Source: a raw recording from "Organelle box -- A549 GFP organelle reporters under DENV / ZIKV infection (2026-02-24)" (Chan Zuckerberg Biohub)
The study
Live A549 human lung adenocarcinoma cells, each well carrying one GFP-tagged organelle marker, are imaged in 3D every 6 h on a spinning-disk confocal. Conditions are dengue virus, Zika virus and two uninfected wells.

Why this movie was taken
It is one field of nine from dengue well C6 with the peroxisome marker PEX3, part of a survey of organelles under infection. It was not chosen for what it shows and may be uneventful. Companion movies with the same marker and fixed contrast show other dengue fields, Zika (D6) and uninfected wells (A6, B6). Left panel: PEX3-GFP, a maximum projection that may not span the cells' whole depth, gamma 0.7, reduced in size; the brightest parts can saturate. Right panel: label-free phase of the same field, one plane, reconstructed from brightfield. 0.352 µm per pixel. Four frames, at 0, 6, 12 and 18 h after the first; filming began a few hours after virus was added, dose not given. No channel reports which cells are infected. Cells can move, divide or detach unseen between frames. Bleaching, drift and focus are uncorrected. Fields of one well may overlap and are not independent replicates.

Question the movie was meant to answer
Do the peroxisome signal and the cells' number, shape or appearance change over 18 h in the dengue well, and if so, how?

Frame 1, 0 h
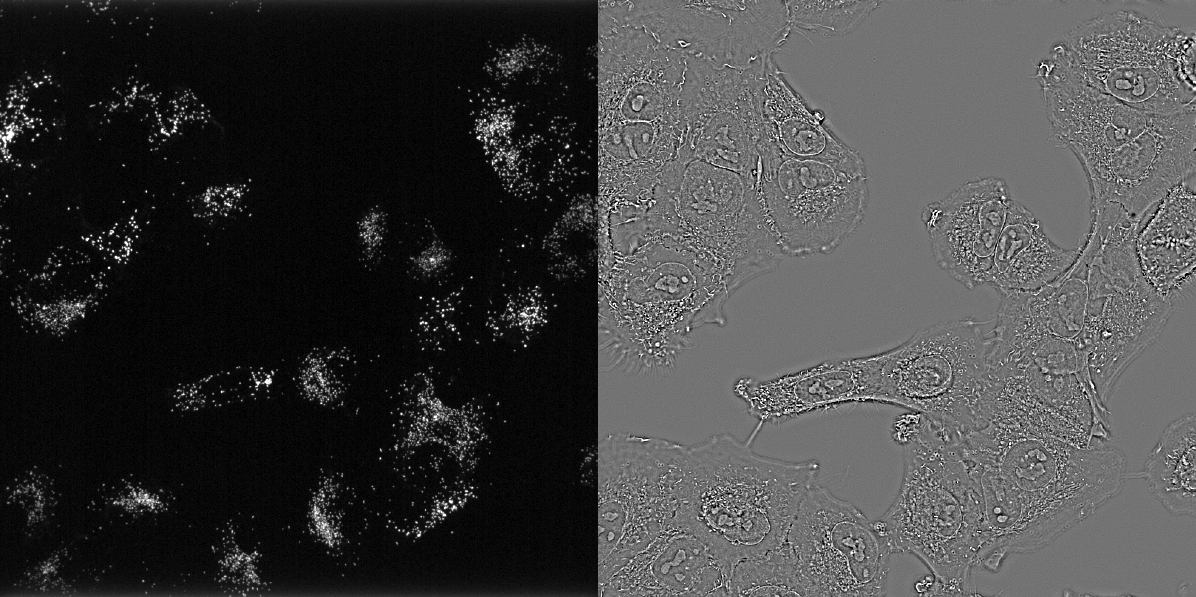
These A549 cells are epithelial-like carcinoma cells growing as spread, loosely joined islands with open substrate between them, and their peroxisomes are marked by PEX3-GFP. PEX3 sits in the peroxisomal membrane and docks PEX19, the chaperone that delivers other membrane proteins. Peroxisomes oxidise very-long-chain fatty acids, break down hydrogen peroxide, make ether lipids and carry a pool of the antiviral adaptor MAVS. In other work, dengue capsid bound PEX19 and infected cells lost peroxisomes, though for Zika capsid that loss did not require PEX19 binding [PMC8874546]. The survey asks whether peroxisome number or arrangement shifts here.

A few hours after virus addition the culture looks healthy and is proliferating. One thickened cell at the right edge is in metaphase: its nuclear envelope is gone and its chromosomes line up as a plate. Its peroxisomes leave the plate region empty and lie on both sides of it, resembling the grouping around spindle poles reported in dividing HeLa cells [PMC2633614]. Most other cells are flat, with thin margins and prominent nucleoli. Small, rough clumps at a few edges may be blebs or debris.

In interphase cells, peroxisomes are mostly separate puncta beside or around nuclei, probably held there by microtubule transport. Some cells carry many fine puncta, others fewer, brighter ones, and one elongated cell has a tight bright cluster. Uneven PEX3-GFP expression could explain this, and excess PEX3 can itself cluster peroxisomes. This frame is an early reference, not an uninfected baseline.

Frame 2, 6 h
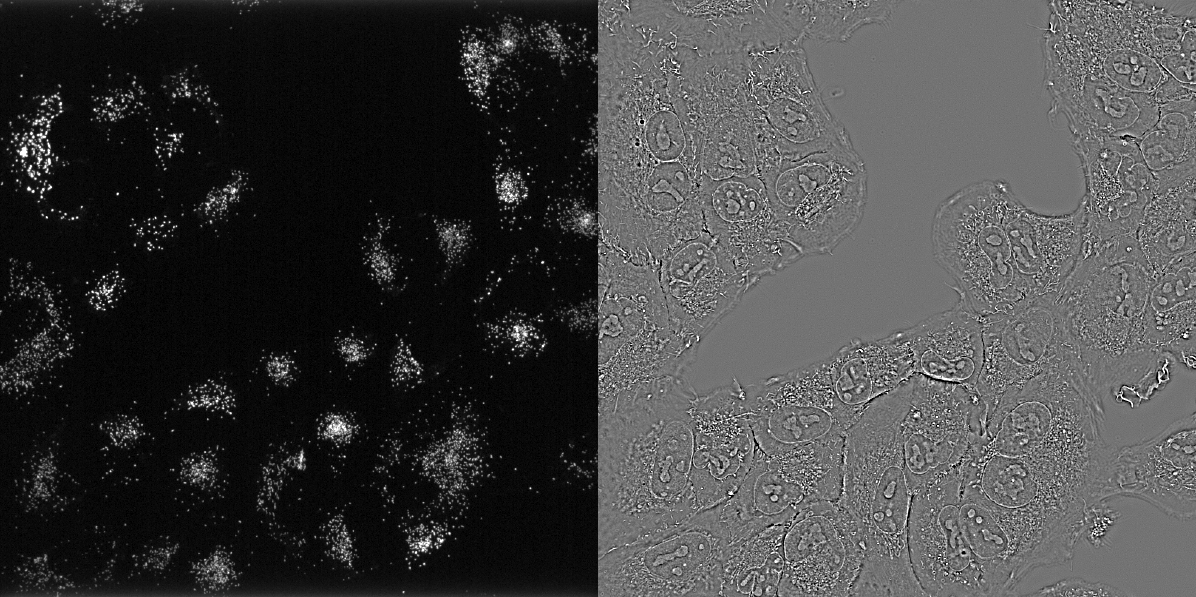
The A549 cells are still multiplying and closing ranks, with no sign of virus-driven damage. The metaphase cell at the right edge is gone, and flat cells with complete nuclei and their own peroxisome groups now occupy its place, so it has probably divided, although the split itself fell between frames. About 36 nuclei are in view, against about 28 at the start, so division probably adds to any migration into the field. The lower island and the elongated pair have joined across the substrate that separated them, several smaller cells sit side by side along the new bridge, and the two-cell cluster nearby has flattened and broadened its contact with its neighbours. Bare substrate has fallen from roughly 29% to 19% of the field. Rough clumps beside the right-hand cells are probably dead-cell remnants, too few to suggest widespread killing.

Peroxisomes remain abundant, mostly as separate puncta in compact groups beside nuclei, and their number has risen about in step with the nuclei. The tight bright cluster in the elongated cell is no longer evident, so it was probably a passing arrangement, or that cell moved or divided. One lower cell has short rod-like peroxisomes and a bright streak about 5 µm long, perhaps from elongation or alignment along microtubules, though movement during the z-stack could also stretch puncta. So far, there is no general peroxisome loss.

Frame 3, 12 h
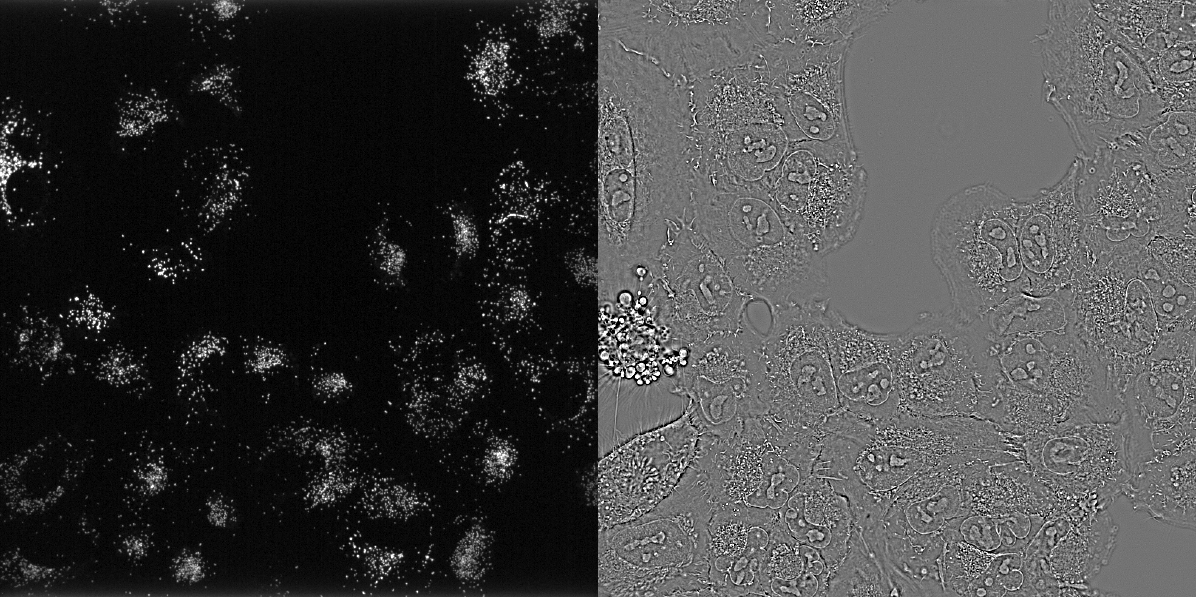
The A549 cells are still closing open substrate and still dividing. The upper-left island has met the lower one, sealing the channel between them, probably mainly by spreading and migration.

At the left edge, a cell has broken into a mass of rounded blebs, as expected of apoptosis; scattered PEX3-GFP puncta persist within it. Dengue can kill A549 cells, but one such death also fits ordinary turnover, and infection status is unknown. Just below, the thicker, sharply outlined cell is in mitosis, not dying. It has no nuclear envelope or nucleoli, its chromosomes form a radial rosette, as in prometaphase or a plate seen face-on, and its peroxisomes ring that empty centre. Its margin borders a newly bared patch of substrate crossed by thin fibres, so mitotic rounding, the neighbour's death, or both probably opened the patch. Most other cells remain flat, with intact nuclei and nucleoli.

Peroxisomes persist as abundant puncta, mostly beside nuclei, though some right-hand cells spread them widely. The streak and rods of the lower cell at 6 h are no longer evident, but a right-hand cell now shows a brighter curved line about 10 µm long beside its nucleus. It may be one elongated peroxisome or several in a row, perhaps along a microtubule, and motion during the z-stack remains possible. The brightest cell has shifted toward the left edge, so its partial exit is not peroxisome loss.

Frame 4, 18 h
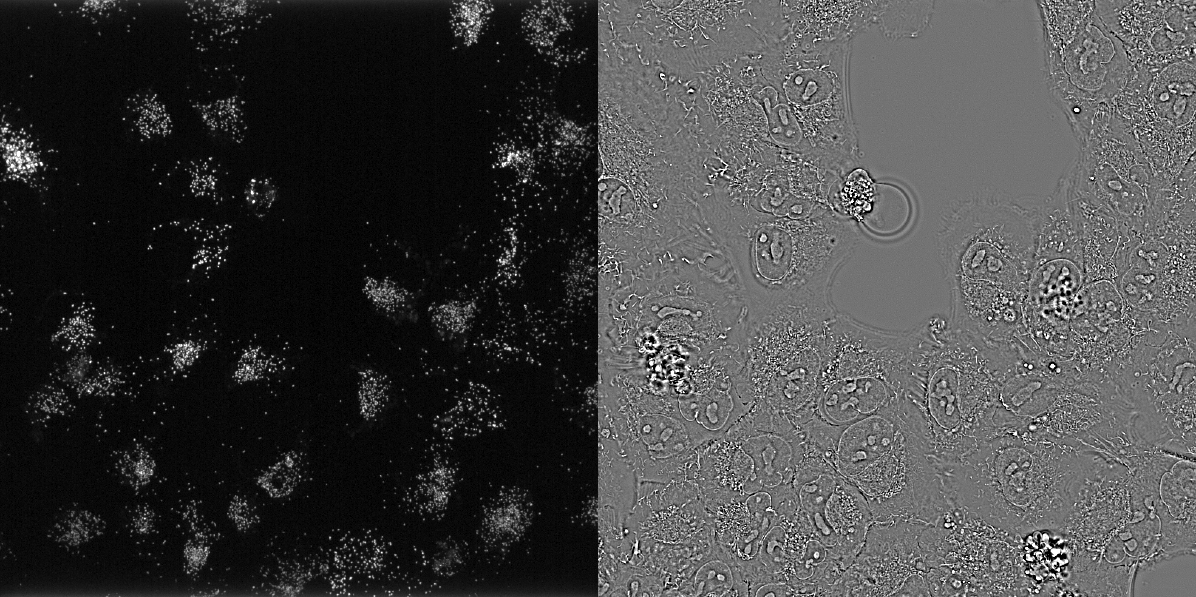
Dying cells or their remains are now present in more places, while the surviving A549 cells keep their spread and their peroxisomes. At the free edge of the upper-left island, one cell has shrunk into a granular ball beside a large, thin-walled bubble, probably a membrane bleb from late apoptosis or secondary lysis. Another blebbed mass lies near the lower right, and coarse granules overlie a nucleus in the joined right-hand island, probably in one cell of the former two-cell cluster. The earlier dying cell's remains probably persist at the left. Dengue could be contributing, but so could crowding, imaging stress or ordinary turnover.

The shrunken cell shows diffuse PEX3-GFP with a few bright puncta, and the lower-right mass and the left remains show haze with weak puncta, probably from peroxisome breakdown or autofluorescence in dying cells. A fainter haze also lies over vesicular granules beside an intact nucleus in the former two-cell cluster, so diffuse signal alone does not prove death. The granule-bearing cell still has abundant separate puncta beside its nucleus. Intact cells generally keep many, mostly perinuclear, so there is no general peroxisome loss.

The mitotic cell at lower left is gone, and flat cells with complete nuclei cover its site and the bared substrate. It has probably finished dividing and respread, though its daughters cannot be told from neighbours.

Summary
A549 cells spread, divide and seal against one another. Their peroxisomes, marked by PEX3-GFP, handle lipid oxidation and peroxide and carry some antiviral MAVS.

At 0 h, flat islands were separated by wide substrate, peroxisomes were mostly separate puncta beside nuclei, and one right-edge cell was in metaphase. By 6 h, flat cells had replaced it, the lower and middle groups had joined and more nuclei were in view; the upper-left and lower islands already touched at the far left. At 12 h, that channel had closed, one left-edge cell had broken into blebs, and its neighbour was in mitosis beside bared substrate. By 18 h, flat cells covered that site, but a gap remained between the upper islands. A shrunken edge cell with a large bubble, a blebbed lower-right mass and granules over a right-hand cell indicated more death or debris.

Intact cells kept many peroxisomes throughout. In both mitotic cells they surrounded a chromosome region left empty. The bright cluster at 0 h and the streaks at 6 and 12 h were local and did not persist.

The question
Partly answered. Cell cover rises from about 71% of the field to 86% at 12 h and 88% at 18 h, and visible nuclei from about 28 to the high thirties, then level off. Two mitotic cells show that division contributes. Most cells stay flat, with intact nuclei; conspicuous death appears at 12 h and in more places at 18 h. Resolvable puncta stay near 70 per visible nucleus, with no general loss, clumping or elongation.

Three uninfected fields also filled in, and some held debris or rounded cells, so neither is specific to dengue. Resolvable puncta per field rose about 13–29% in three dengue fields, this one included, and about 38–73% in the three uninfected ones. Starting densities differed, fields within a well are not independent, and nuclei were not counted in the controls, so this may reflect slower cell increase, fewer peroxisomes per cell or chance. Bleaching, focus and uneven expression could hide a modest change. Without an infection marker, nothing here can be assigned to dengue; infected cells may be few, and in other work A549 stress responses to dengue appeared at about 24 h [PMC2045667].

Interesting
1. Living neighbours may be engulfing dead cells. At 18 h, coarse granules lie beside or over nuclei of otherwise flat cells, at the left and in the right-hand island, where the cell keeps abundant peroxisomes. Low confidence: debris could rest on top, or that cell could be starting to die. Z-resolved membrane and lysosome dyes with frequent imaging would tell.

2. Dying cells at 18 h have diffuse PEX3-GFP and few bright puncta, perhaps because peroxisomal membranes break down, whereas the blebbed cell at 12 h still had puncta. Moderate confidence in the pattern, low in the cause: autofluorescence or rounding could blur the signal, and a fainter haze also lies beside an intact nucleus. A second peroxisomal protein, a caspase reporter and untagged cells would separate these.

3. Peroxisome groups coincide with granular cytoplasm in phase: across the cell-covered area the two correlate in every frame (about 0.4, against about 0 when one image is shifted). This may be a shared organelle-rich zone beside the nucleus containing lipid droplets or lysosomes. Good confidence in the overlap, low in granule identity. Droplet and lysosome dyes, with microtubule depolymerisation, would test it.

